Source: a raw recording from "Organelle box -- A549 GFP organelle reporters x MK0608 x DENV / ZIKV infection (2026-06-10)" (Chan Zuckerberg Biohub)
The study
Live human lung adenocarcinoma A549 cells carry one GFP organelle marker and one mCherry virus reporter. Wells combine MK-0608 (30 µM, an inhibitor of viral genome replication) or DMSO vehicle with no infection or with dengue or Zika virus. Fields were imaged in 3D on a spinning-disk confocal.

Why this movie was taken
It is one of 9 fields from well 012, uninfected with DMSO, the control for the Zika and drug wells. Fields may overlap and are not independent replicates. Top left: GFP-SEC61B (endoplasmic reticulum), a maximum projection that may not span the cells' whole depth. Top right: label-free phase, one plane. Bottom left: mCherry pAL17, a Zika translocation sensor; from general knowledge, such sensors are anchored in the ER and enter the nucleus once cut by the viral protease. Bottom right: merge, GFP green, mCherry magenta. Four frames, at 0, 6, 12 and 18 h after the first; cells can move, divide or detach unseen between them. 0.352 µm per pixel. Fluorescence has gamma 0.7 and fixed contrast, and the brightest parts can saturate; bleaching, drift and focus are uncorrected.

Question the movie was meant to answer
Without virus or drug, how do the ER marker, the sensor's distribution and the cells look over 18 h, and does anything change?

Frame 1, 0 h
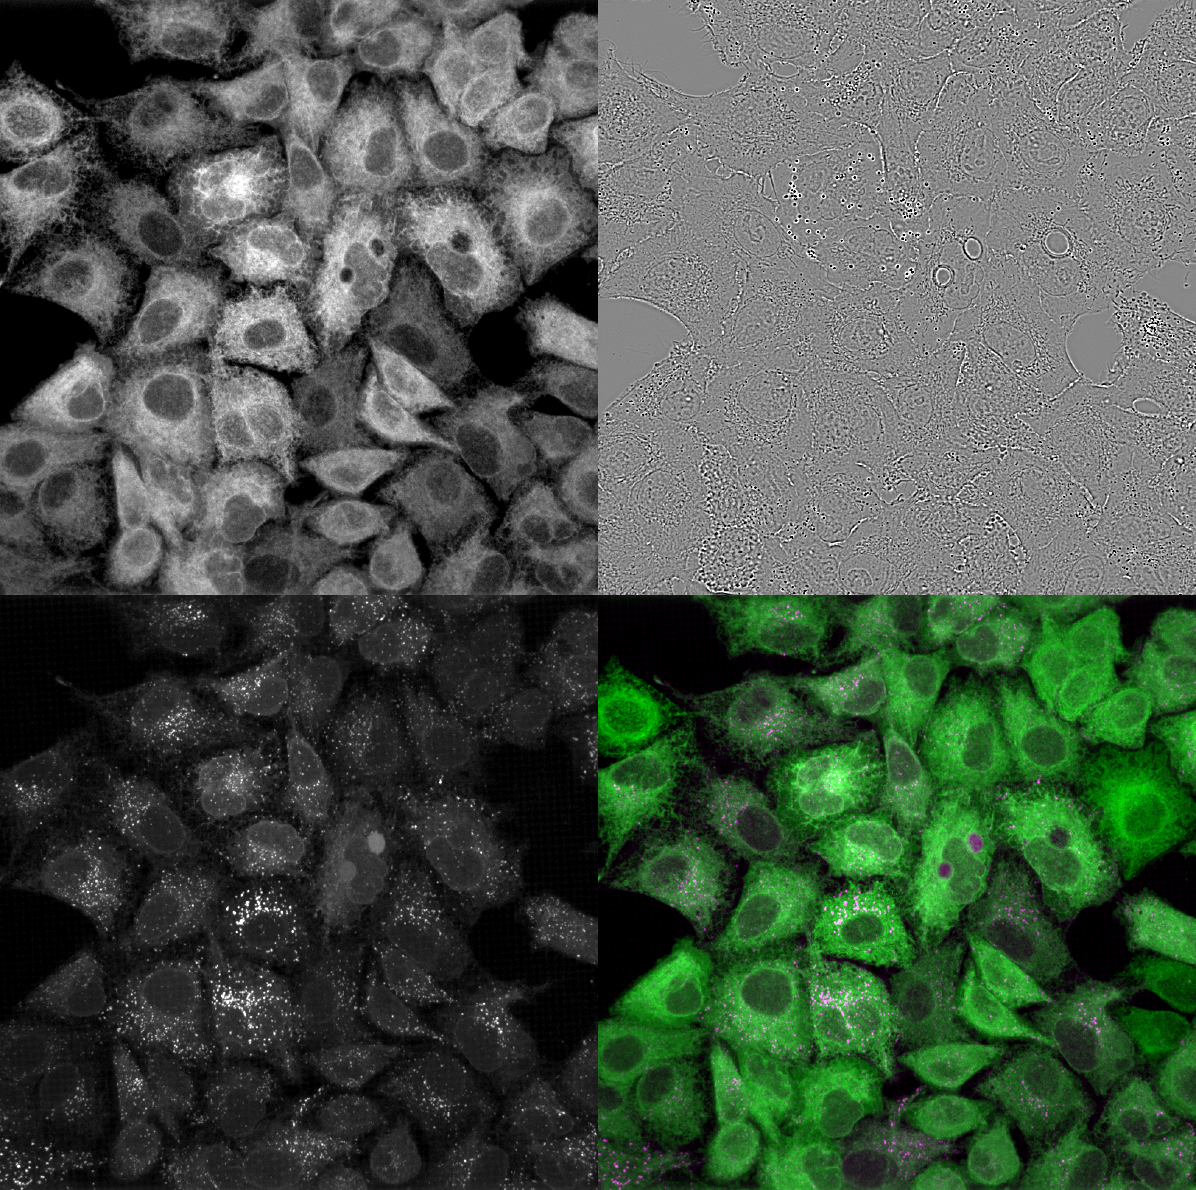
These A549 cells form a nearly confluent epithelial layer, with gaps over about a tenth of the field. SEC61B is a subunit of the ER channel that takes in newly made secretory and membrane proteins, and its GFP tag shows the ER as one continuous system: dense around the nucleus, a lacy network at thin cell edges, and a nuclear envelope rim. Expression differs between cells, as expected in a reporter population.

Flaviviruses replicate on remodelled ER, and the Zika protease would cut the sensor from its ER anchor so that mCherry enters the nucleus, as in a similar published reporter [PMC9640912]. Without virus or drug, this well tests how stable the ER and uncut sensor are by themselves.

At the start, most nuclei are darker than or similar to the cytoplasm beside them in the sensor channel, so there is no clear nuclear accumulation. The sensor is a faint cytoplasmic haze, with a nuclear rim in some cells, plus bright, mostly perinuclear puncta that vary greatly between cells. These are probably lysosomes or autophagic bodies, where red fluorescent proteins can resist degradation [PMC9385206], although aggregates or Golgi are possible. One cell holds two round, SEC61B-free compartments about 5 µm wide and filled with mCherry, ringed in phase and so probably vacuoles. Its neighbour has a larger one whose mCherry does not exceed that of its cytoplasm. Several cells have lobed or multiple nuclei, so these irregularities exist without infection.

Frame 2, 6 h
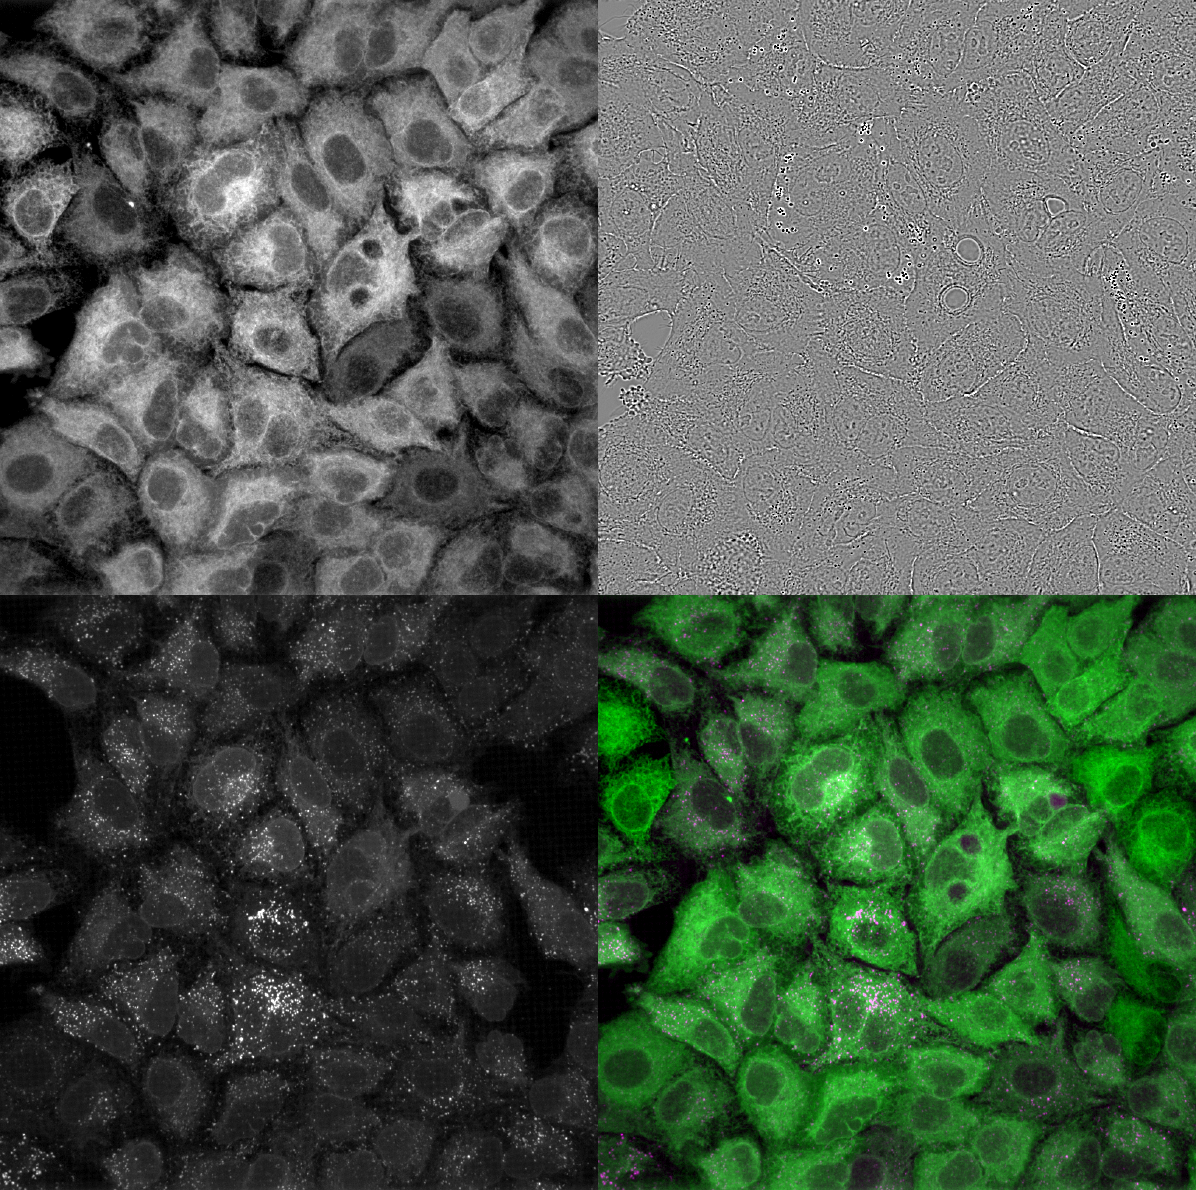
The monolayer keeps rearranging while its ER organisation holds. A549 cells are motile and proliferative, and over these 6 h the cell-free area falls from about 10% to 3% of the field, probably by spreading and crawling. Division may contribute, but no clear mitotic cell is caught and many neighbours cannot be matched. SEC61B still marks a dense perinuclear ER, lacy edges and nuclear rims, so moving cells carry the network with them without losing its basic layout.

The sensor still shows no clear nuclear accumulation, as expected without viral protease. Puncta remain clustered beside the nuclei of the same two heavily loaded cells, one of them binucleate. That persistence fits a long-lived lysosomal pool, but also stable aggregates.

The two vacuoles of one cell have widened from about 5 to 6 µm, roughly doubling in volume, while their mCherry fell two- to threefold to near the cytoplasmic level. The surrounding cytoplasm changed little, so fluid entry diluting the contents is more likely than bleaching; degradation or focus could contribute. The neighbour's vacuole does the opposite: it is smaller and angular, and its mCherry now exceeds the cytoplasm. That would fit water loss concentrating its contents, unless this is a new vacuole. A sensor-carrying cell now abuts it, perhaps a sister, so the neighbour may have divided. Vacuole volume therefore changes both ways without infection.

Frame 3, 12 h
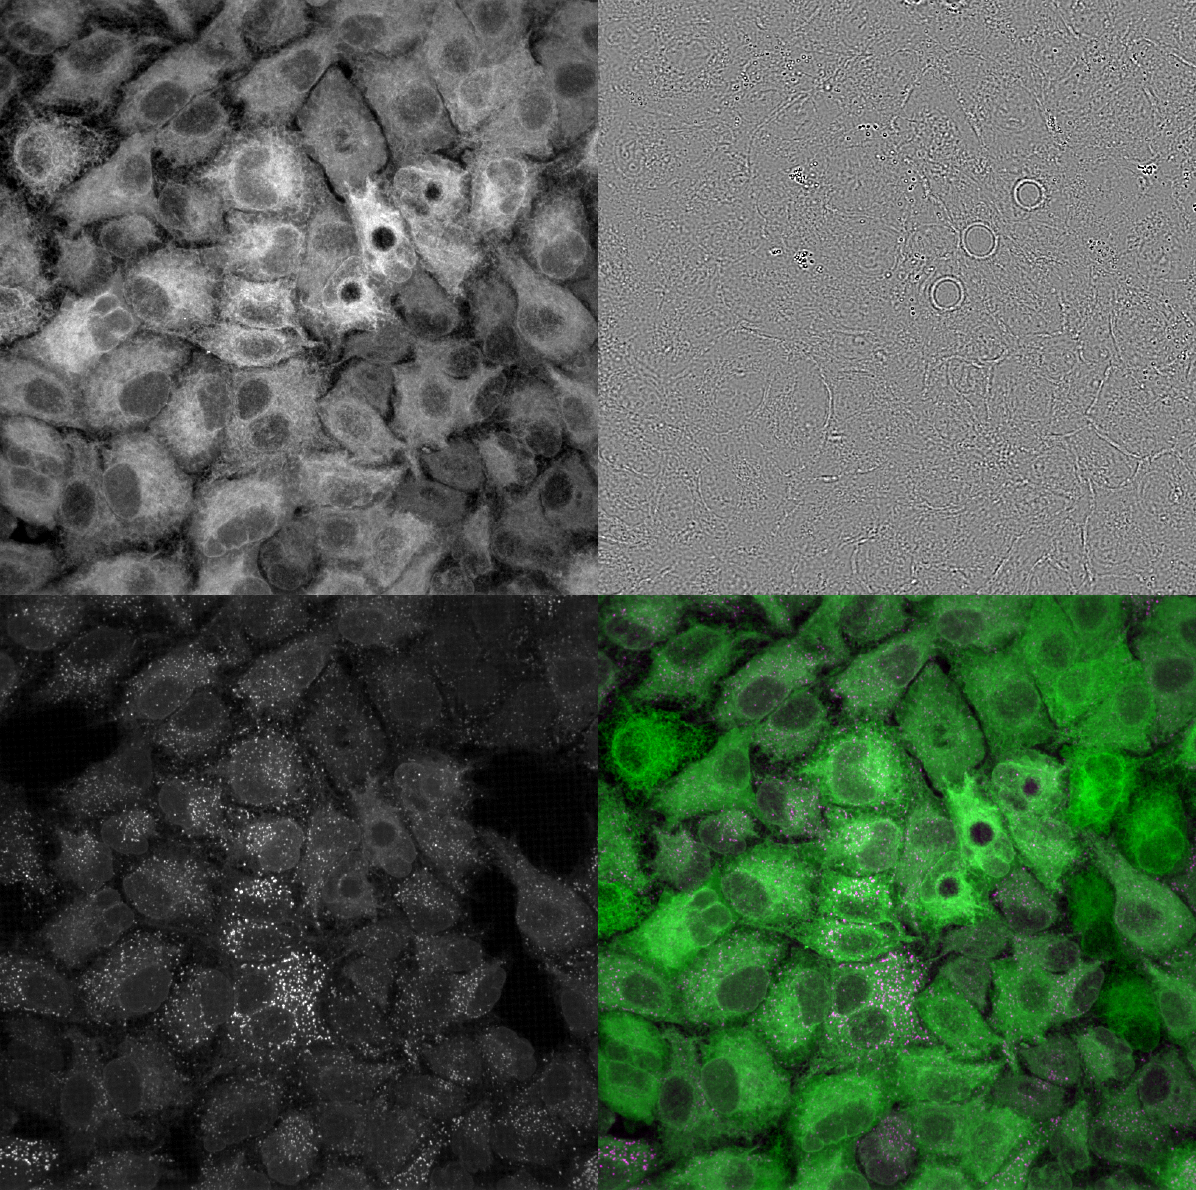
Between frames, cells in this uninfected sheet have probably divided. The mononucleate, puncta-loaded cell is replaced by two adjacent cells that hold similar shares of punctate sensor, roughly 53:47, as expected if daughters split a long-lived pool at mitosis. Its binucleate neighbour keeps both nuclei and its puncta, now slightly more spread out. Another large cell, in a place held at 6 h by a cell with an intact nucleus, has no nuclear outline and only a small ER-poor patch. This is probably mitosis, since the spindle occupies an ER-free zone once the envelope breaks down in other human cells [PMC9066052], although the cell is not rounded and its chromosomes are unlabelled.

The two vacuoles now appear to lie in separate, contracted cells with spiky edges and denser ER, one with a lobed nucleus. Division with one vacuole per daughter is plausible, although rearrangement cannot be excluded. Both now hold less mCherry than the cytoplasm, and one has widened further. The neighbour's vacuole has become round again and lost the mCherry excess it had at 6 h.

The sheet has filled nearly all its gaps, and SEC61B keeps its perinuclear, lacy and nuclear-rim pattern. Sensor-expressing cells show no clear nuclear accumulation. Some SEC61B-bright cells have almost no sensor signal, so they could not report protease activity.

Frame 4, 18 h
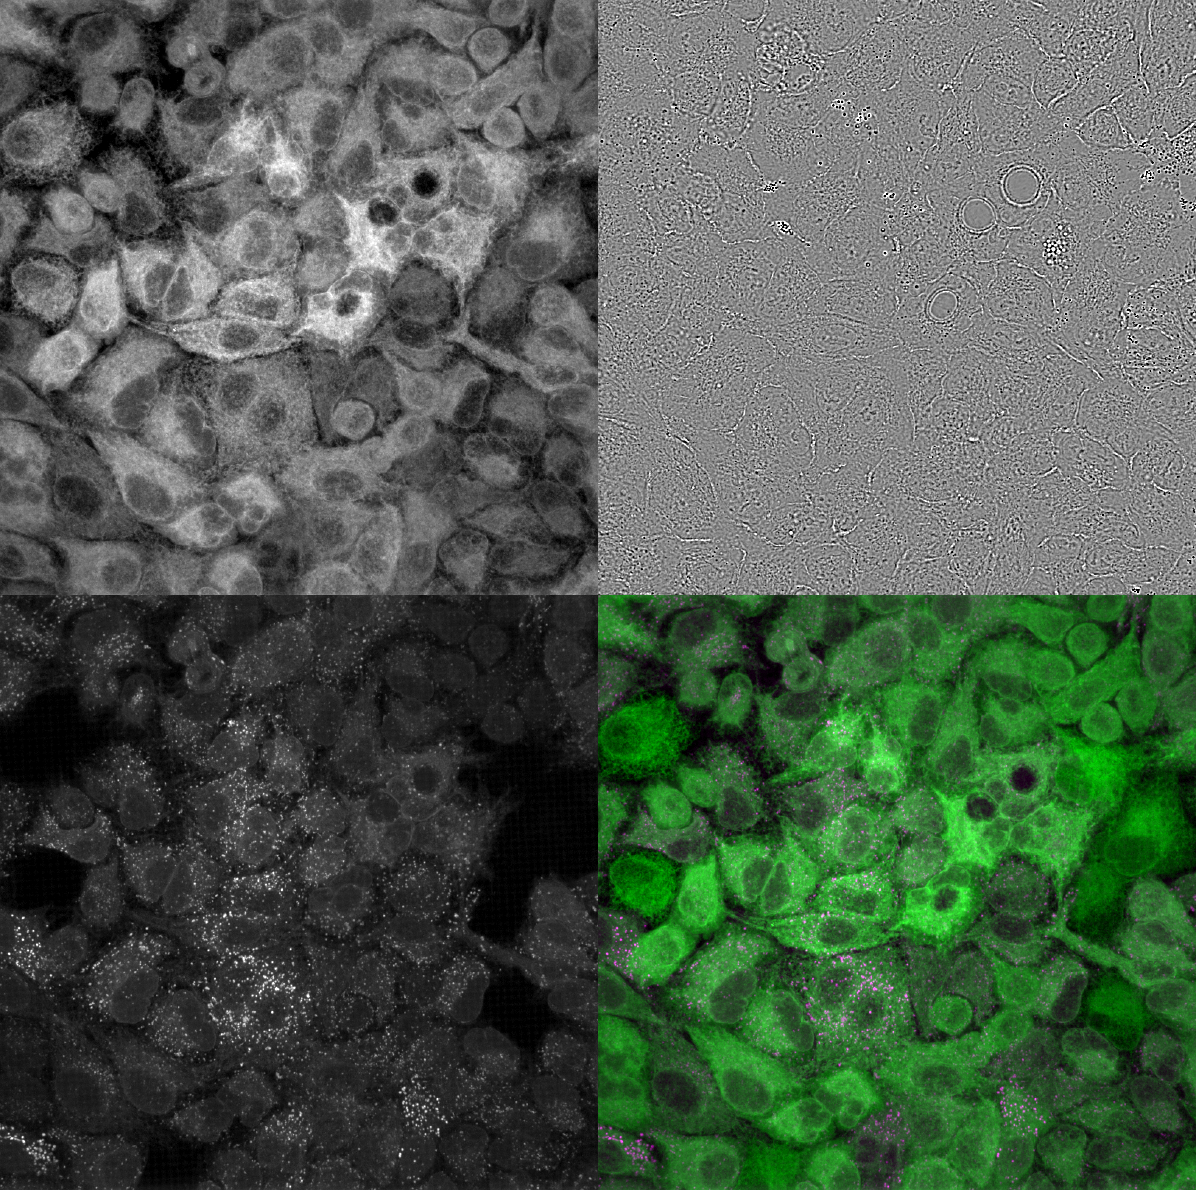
The uninfected sheet is becoming more crowded and heterogeneous. Small, rounded cells now lie among and apparently on top of flatter ones, some in pairs. Several keep a nuclear rim of SEC61B, so they are not obviously mid-mitosis, but one touching pair lacks clear rims and one of its cells has a small ER-poor slit, so it may be finishing division or rounding before death. Two mononucleate cells now sit where a flat cell without a nuclear outline lay at 12 h, which fits its division. Other rounded cells could be recent daughters, cells loosening before detachment, or cells engulfed by a neighbour.

The two puncta-loaded cells remain side by side, consistent with sisters, and one has stretched into a spindle. Their punctate sensor has fallen by roughly a quarter. The binucleate cell's individual puncta are dimmer, yet more numerous and dispersed, and their summed signal has not fallen. Puncta therefore redistribute or go out of focus there, and net loss by lysosomal turnover is not shown.

The neighbour's vacuole has swollen markedly, and its mCherry has dropped to about half the cytoplasmic level, repeating the first cell's course and fitting dilution. The other two persist, one now oval.

ER layout holds in most cells, and no sensor-expressing cell shows clear nuclear accumulation. Over 18 h, then, cell shape, puncta and vacuoles change without virus or drug, so none alone would indicate infection.

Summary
Uninfected A549 cells carry SEC61B throughout one continuous ER, from nuclear envelope to lacy edges. The mCherry sensor should stay ER-anchored unless viral protease cuts it. At 0 h the cells form a sheet with gaps over about 10% of the field. The sensor is a faint cytoplasmic haze with perinuclear puncta, probably lysosomal, and one cell holds two mCherry-filled vacuoles. By 6 h the gaps have shrunk to about 3%, and those vacuoles have enlarged and lost most of their mCherry contrast, while a neighbour's vacuole has shrunk and gained it. By 12 h a puncta-loaded cell has been replaced by two similarly loaded neighbours, which suggests division; another cell lacks a nuclear outline, probably in mitosis; and the two vacuoles appear to lie in separate, contracted, SEC61B-bright cells. By 18 h the sheet is crowded, with small rounded cells among or over flatter ones. The neighbour's vacuole, which lost its mCherry excess by 12 h, has swollen markedly, and puncta in the most heavily loaded cells look dimmer and more dispersed. Most cells keep their basic ER organisation throughout.

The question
Largely, nothing virus-like changes. All four frames show perinuclear, lacy and nuclear-rim ER, and no sensor-expressing cell shows clear nuclear accumulation. By contrast, in one Zika field with vehicle from the same experiment, mCherry fills many nuclei by 12 and 18 h, so the reporter can show cleavage. What changes here is cell position, crowding and shape, ER density in contracted cells, punctum distribution and vacuole size. These changes occur without virus or drug, so none alone would indicate infection. Some nuclei match their cytoplasm in the sensor channel, so the baseline ratio needs measuring. Some SEC61B-bright cells lack visible sensor and cannot report. Six-hour gaps hide brief events, intensity trends are uncorrected, and a few fields from single wells cannot establish the variability of either condition.

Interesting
1. Vacuole size and mCherry move in opposite directions. Two vacuoles swell and fade two- to threefold (0–6 h), while the neighbour's is smaller and brighter at 6 h, then fades by 12 h and is swollen by 18 h. Water entry and loss could dilute and concentrate trapped mCherry, though the neighbour's 6 h vacuole might be a new one. I am confident of the swelling, but not of the cause. Test with LAMP1 and dextran labelling, integrated mCherry per vacuole from full z-stacks, and V-ATPase or PIKfyve perturbation.

2. Sensor puncta seem to pass almost equally to both probable daughters (12 h). At 18 h those cells hold about a quarter less punctate signal, but the binucleate cell's sum does not fall as its puncta disperse. Confidence is moderate for inheritance and low for turnover. Test with ten-minute imaging, LysoTracker, bafilomycin and a bleaching control.

3. At 18 h one small, rounded cell with its own SEC61B nuclear rim lies within a dimmer, flat cell's outline, with a sensor-poor halo around it. It could be engulfed (entosis) or resting on top, and the projection cannot tell. Confidence in engulfment is low. Test with z-sections, a membrane dye, a death marker and ROCK inhibition.

